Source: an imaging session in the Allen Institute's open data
# At rest, the upper layers of visual cortex answer the end of a familiar picture

A head-fixed mouse on a wheel watched eight familiar pictures flash by for an hour, with nothing to do and nothing to earn. It ran, stopped, sat for minutes and ran again. While it ran, excitatory neurons in the upper layers of its primary visual cortex fired most when a picture was on the screen. Once it had been sitting for half a minute or so, they fired most in a brief, sparse volley about 90 ms after the picture had gone.

Behavioural state therefore changed when this circuit responded and which cells took part, as well as how strongly. A second surprise is that the mouse's own eye movements were followed by larger bursts than the pictures were.

## The circuit and the experiment

Excitatory cells in layer 2/3 combine visual input from layer 4 and the thalamus with local inhibition, feedback from other areas and signals about movement and arousal. They send the result to higher visual areas. Earlier work with this task found that they respond more weakly and more selectively to familiar pictures than to new ones (Garrett et al., 2020, eLife).

Here 207 of these cells were imaged 175 µm below the surface, in a patch about 350 by 400 µm, in a seven-month-old female. They carried the calcium indicator GCaMP6f. Activity is given as calcium events per cell per minute; events mostly reflect bursts and miss many single spikes. The neuropil, the mesh of axons and dendrites between the cell bodies, supplies a second measure of pooled excitatory activity.

The mouse had been trained to lick when the picture changed and had seen this set in 29 earlier sessions. On this day the spout was withdrawn. Each picture appeared for 250 ms, followed by 500 ms of grey, and repeated until another replaced it. There were 4,594 flashes, including 355 changes, and 203 further flashes were omitted. Five minutes of grey came before and after, and a natural film closed the session.

The mouse ran in 164 bouts, typically lasting 6 s at 30 cm/s. About 32% of flashes fell during running and 35% during pauses, meaning the first 20 s after a stop. Another 26% fell during rest, meaning stillness beyond 20 s. The longest rest exceeded four minutes. At rest the pupil was 18% narrower than during running.

## 1. Rest moves the peak of firing from the picture to its end

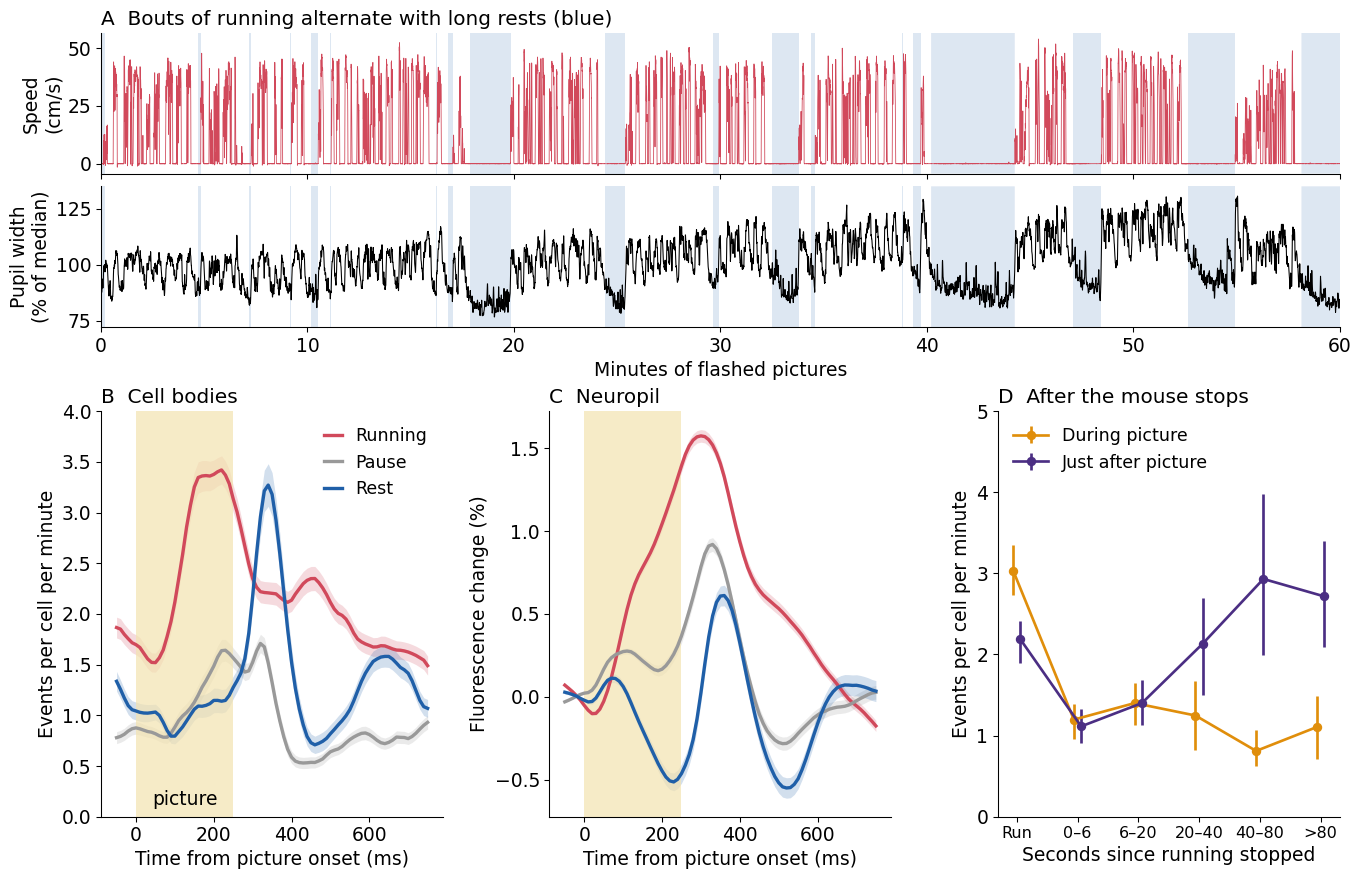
*Behaviour across the hour (A), average responses to repeated pictures (B, C) and their change after a stop (D). Yellow marks the picture. Bands are standard errors; bars in D are 95% intervals.*

During running, cells produced 3.0 events per minute during a repeated picture (80–280 ms after it appeared) and 2.2 just afterwards (280–400 ms). At rest the figures were 1.1 and 2.6, so the main difference was the loss of early firing. The ratio of late to early firing went from 0.72 (95% interval 0.65–0.80) to 2.5 (1.8–3.4), or to 1.5 if the whole grey gap is counted as late. The neuropil changed sign. It brightened by 1.1% during the picture when the mouse ran. At rest it dimmed by 0.4%, then jumped by 1.0% when the picture ended.

Two processes with different speeds made this reversal. Firing during the picture collapsed within the first six seconds of a stop, from 3.0 to 1.2, and stayed low. Firing after the picture also fell at first, to 1.1, but then climbed to 2.1 after 20–40 s and 2.9 after 40–80 s. Among stationary moments, the shift in the neuropil was greater when the pupil was smaller. When the mouse set off after a long rest, the early response returned within five seconds.

Late firing exceeded early firing in nine of ten separate rests and for six of the eight pictures. The reversal survived leaving out the most effective picture, flashes near eye movements, or periods with drooping eyelids. It also survived stricter removal of neuropil light from the cell bodies. Sideways brain movement locked to the flashes averaged under 0.1 µm. The volley was concentrated, however: ten cells supplied just over half of it, and without them the resting ratio was about 1.3.

Time in the session did matter. The resting ratio was only 1.2 in the first half hour, not clearly above one, and 3.5 in the second. The halves differed even at equal times after a stop. The running ratio was 0.72 in both, so the cells were not simply fading.

Running is known to raise visual gain. One proposed route is through VIP interneurons, which inhibit other inhibitory cells (Fu et al., 2014, Cell), although that account is incomplete (Pakan et al., 2016, eLife). Loss of such a boost would explain the fast step. The slow step probably reflects falling arousal. In that state a familiar picture may recruit more inhibition than excitation, and the cells rebound when it ends. Inhibition was not measured here.

## 2. The end of a picture has its own cells and its own code

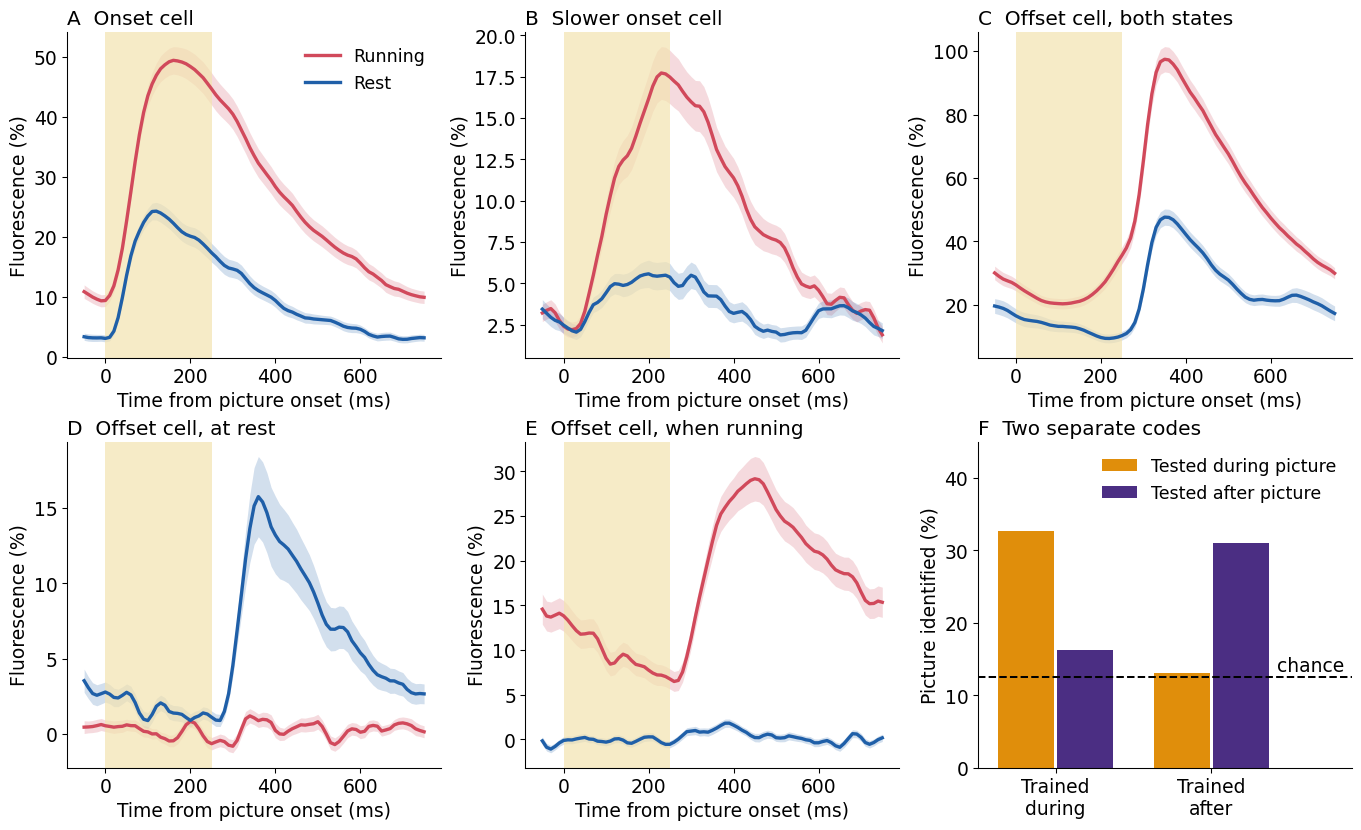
*Five strongly responding cells, each shown with an effective picture (A–E). In F, a classifier learns picture identity from events in one period and is tested on unseen flashes in either period.*

Eighty-five cells (41%; 63–118 with stricter or looser criteria) showed a rise in calcium locked to the flash cycle, where about one would be expected by chance. Forty-three rose during a picture and are called onset cells here. Thirty-three rose promptly after it and are called offset cells. Only nine cells were both. The remainder rose later in the grey gap.

Both kinds were selective. Thirty-two of the 43 onset cells and 22 of the 33 offset cells responded detectably to just one picture. Of 60 cell–picture pairings with an onset response, only three also had an offset response. Offset cells were the more punctual. They reached half their peak a median of 68 ms after the picture vanished, with the middle half of cells between about 50 and 90 ms. Onset cells took a median of 108 ms from its appearance and spread from 60 to 170 ms.

Events from a single flash identified the picture 33% of the time during the flash and 31% of the time after it, against a chance level of 12.5%. A classifier trained on one period largely failed on the other, scoring 16% and 13%. Each period's picture-specific pattern was highly repeatable between separate sets of trials, with correlations above 0.9, yet the two patterns correlated at only about 0.1. The late activity is thus a second representation, carried largely by other neurons.

The simplest mechanism is that a return to grey is itself a visual stimulus. Every bright patch darkens and every dark patch brightens, which suits cells with the opposite contrast preference. Release from picture-specific inhibition could add to this. Because all flashes had the same length, a true response to the ending cannot be strictly separated from a response with a long fixed delay.

## 3. State changes which cells respond

If arousal acted only as a volume control, all cells would weaken together at rest. Onset cells came close to this. On trials not used to select them, 23 of 30 responded more during running, and their average response was 2.2 times its resting size.

Offset cells had no common preference. In the same test, 14 of 34 were stronger during running and 20 at rest, and the group average barely changed. Some responded in both states. Others were nearly all-or-none. One gave a 12% calcium rise after its picture at rest and about 1% during running, while another responded almost only during running. Most kept their preference when gaze direction was matched. Counting all activity across the flash cycle, 70 cells were more active during running and 25 at rest, where chance would give about five of each.

The late volley did not make up for the lost information. Using the full calcium signal from both periods, a classifier identified the picture on 72% of running flashes, 45% of pause flashes and 43% of resting flashes. Nearly all the loss came with stopping. A classifier trained during running scored 34% at rest, so part of the code carried over.

A plausible explanation is that offset cells mix two inputs in different proportions: a direct visual drive that running amplifies, and a rebound that low arousal permits. This remains a guess.

## 4. At rest, each flash interrupts the background firing

At rest the volley peaked about 340 ms after picture onset. Firing then dipped and rose again near 640 ms, to 1.9 times the trough (1.5–2.5). This second wave was mainly a recovery. It reached 1.6 events per minute, the same as when a flash was omitted, whereas firing fell to about 60% of that level during the picture and 50% in the trough. It also came largely from different cells. The 20 most active on the long grey screens supplied 41% of the second wave but only 9% of the volley.

Firing sagged again before the next picture, so a weak oscillation near 3 Hz may ride on the recovery. Neuropil fluctuations at 3–5 Hz had four times more power at rest than during running, and three times more with the average flash response removed. But fluctuations at 1–2 Hz tripled too, there was no sharp peak, and an omitted flash revealed no sustained ringing.

Mouse visual cortex has a known 3–5 Hz rhythm tied to its loop with the thalamus (Nestvogel and McCormick, 2022, Neuron). Familiar stimuli can also evoke oscillations near 5 Hz, with reduced firing at stimulus onset (Gao et al., 2021, Journal of Neuroscience). The dips and the volley may belong to this family, although inhibition following each change on the screen could also produce the dips. With no unfamiliar pictures in this session, the role of learning is untested.

Some mice of this genotype have epileptiform discharges (Steinmetz et al., 2017, eNeuro). These volleys look unlike them, since they were selective for pictures and very sparse. More than half of resting flashes brought no detected event in the volley window, and the largest volley involved 18 cells.

## 5. A change restores the early response, and an omission does little

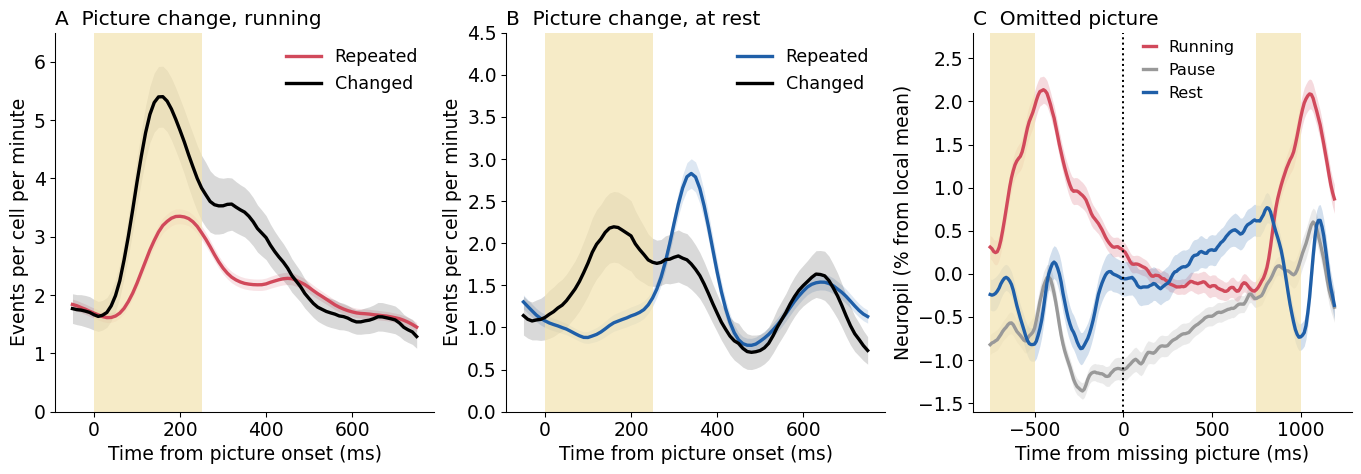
*Changed and repeated pictures during running (A) and rest (B), and the neuropil around a missing flash (C).*

A changed picture evoked 1.7 times as much early firing as a repeated one (1.5–2.0). The advantage held during running (1.5 times), pauses (1.7) and rest (1.9), and it was gone by the second flash. The mouse showed no detectable change in speed or pupil after these changes, so a startle is an unlikely cause.

The late response behaved differently in the two states. During running a change raised it 1.6-fold. At rest a change lowered it to 0.65 of its usual size (0.44–0.91), and the neuropil's late jump shrank too. The reduction in cell firing was borderline once the mix of pictures was balanced. For one flash, the resting circuit looked more like the running one: its neuropil brightened by 0.5% during the picture instead of dimming.

Picture-specific adaptation probably explains this. A different picture arrives through synapses that have not just been used, and its excitation may outweigh inhibition. Repetition would tip the balance back and favour the rebound.

Omissions excited only four cells, all among the most active 8% on the long grey screens. The neuropil drifted up by 0.8% through an omission when the mouse was still, but fell by about 0.5% during running as the previous response faded. This fits a circuit relaxing towards its grey-screen activity and gives little support to a dedicated signal for a missing picture. Strong omission ramps in this task are known mainly from VIP interneurons (Garrett et al., 2020).

## 6. Eye movements bring larger bursts than the pictures

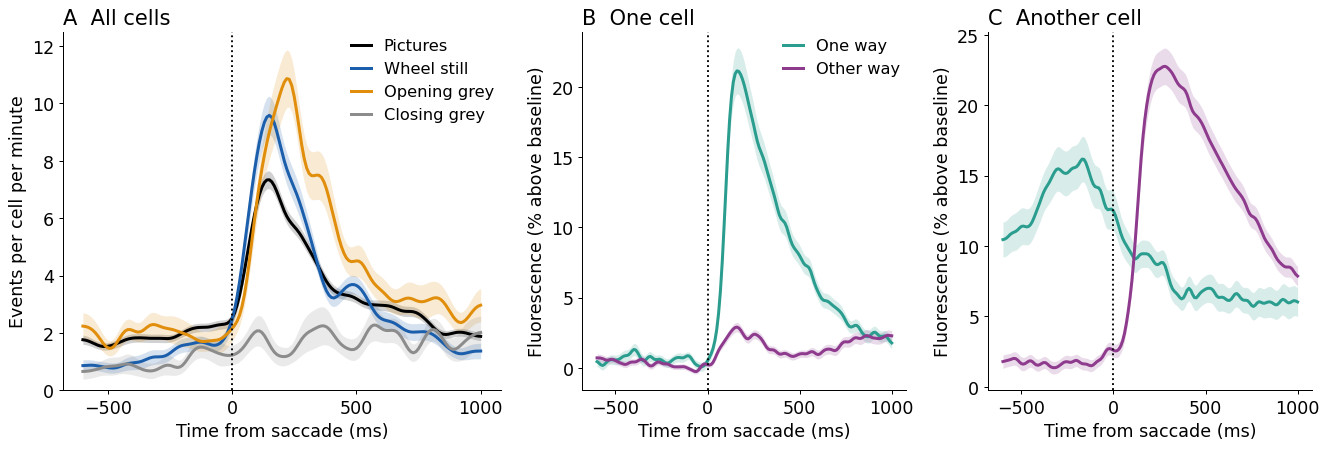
*Population firing around horizontal saccades (A), and two cells that prefer opposite directions (B, C).*

The mouse made 610 clear horizontal saccades, or quick eye movements, before the film began. They came about 12 times a minute during running and 2.5 times at rest. Firing rose from 1.7 to 5.9 events per cell per minute over the following third of a second, peaking near 160 ms. In matched 200 ms windows, a saccade was followed by a rate of 6.9, a changed picture by 3.2 and a repeated picture by 1.9. During running alone the gap was narrower: 6.7, 4.7 and 3.0. The half seconds after saccades made up 7% of the hour and held 22% of its events.

The burst could occur without pictures or locomotion. Firing rose from 1.0 to about 7 when the wheel was still, and from 2.0 to 7.9 on the opening grey screen. On the closing grey screen, however, when the eyelids had narrowed by a quarter, the burst all but vanished (0.8 to 1.7). Overall, firing still rose fourfold after saccades with almost no sideways brain movement. Saccades also accompanied much of the burst at the start of running: starts with a saccade reached 5.9, and those without reached 2.9.

Forty-four cells (21%) responded reliably, and 30 of them distinguished the two directions. Fifteen had no detectable response to the pictures. A classifier that learned saccade direction during the pictures read it with 92% accuracy on the grey screens.

Other work has shown that the pulvinar, a higher-order thalamic nucleus, sends visual cortex a direction-specific saccade signal that persists when the retinas are silenced (Miura and Scanziani, 2022, Nature). That input may contribute. However, the main burst here followed the movement and did not always appear, and the screen's edges also move across the retina. The cell in panel C was already active before saccades in its non-preferred direction, which hints at sensitivity to eye position. Saccades also came with an eyelid twitch and a widening pupil, so visual, motor and arousal contributions cannot be separated.

## 7. Quiet cells are capable, and neighbours are nearly independent

The median cell produced only 0.7 events per minute during the pictures, and the ten busiest supplied 35% of all events during repeated flashes. Average firing over the hour, 1.6 events per minute, lay between that on the opening grey screen (2.1) and the closing one (1.0). Omitted flashes offer a baseline free of this drift. Against them, pictures more than doubled firing during running, from 1.0 to 2.4 over the flash cycle. When the mouse was still they added nothing detectable, and only rearranged activity among cells and in time.

The film doubled the hour's average to 3.2, with 5.2 on its first showing. It drove repeatable responses in 120 cells (58%), including 74 of the 122 that had shown no rise to the flashes. Most of the apparently silent cells were therefore healthy and visual. Narrow tuning probably left them unmatched by eight still pictures, although the film also differed in motion and familiarity.

Position said little about a cell's role. Offset cells were no closer to one another than randomly chosen cells. With picture and state accounted for, flash-to-flash fluctuations correlated at 0.04–0.06 for cells within 20 µm, where shared light may contribute. Beyond 50 µm the correlation was about 0.015 for events, and 0.004 for fluorescence with the neuropil removed. The resting volley thus arises from scattered cells, probably linked by common input or selective connections.

## What this session suggests

These results come from one patch of cortex in one mouse, and its states were observed, not imposed. Within those limits, the same intermingled population carried distinct signals for a picture's arrival, its departure and the direction of eye movements. Running favoured the arrival. Prolonged rest, especially late in the hour, favoured the departure, which a small group of cells marked with a sharp volley. Areas downstream would receive the same picture through partly different cells, and up to about 200 ms later, depending on what the animal had been doing for the past minute.

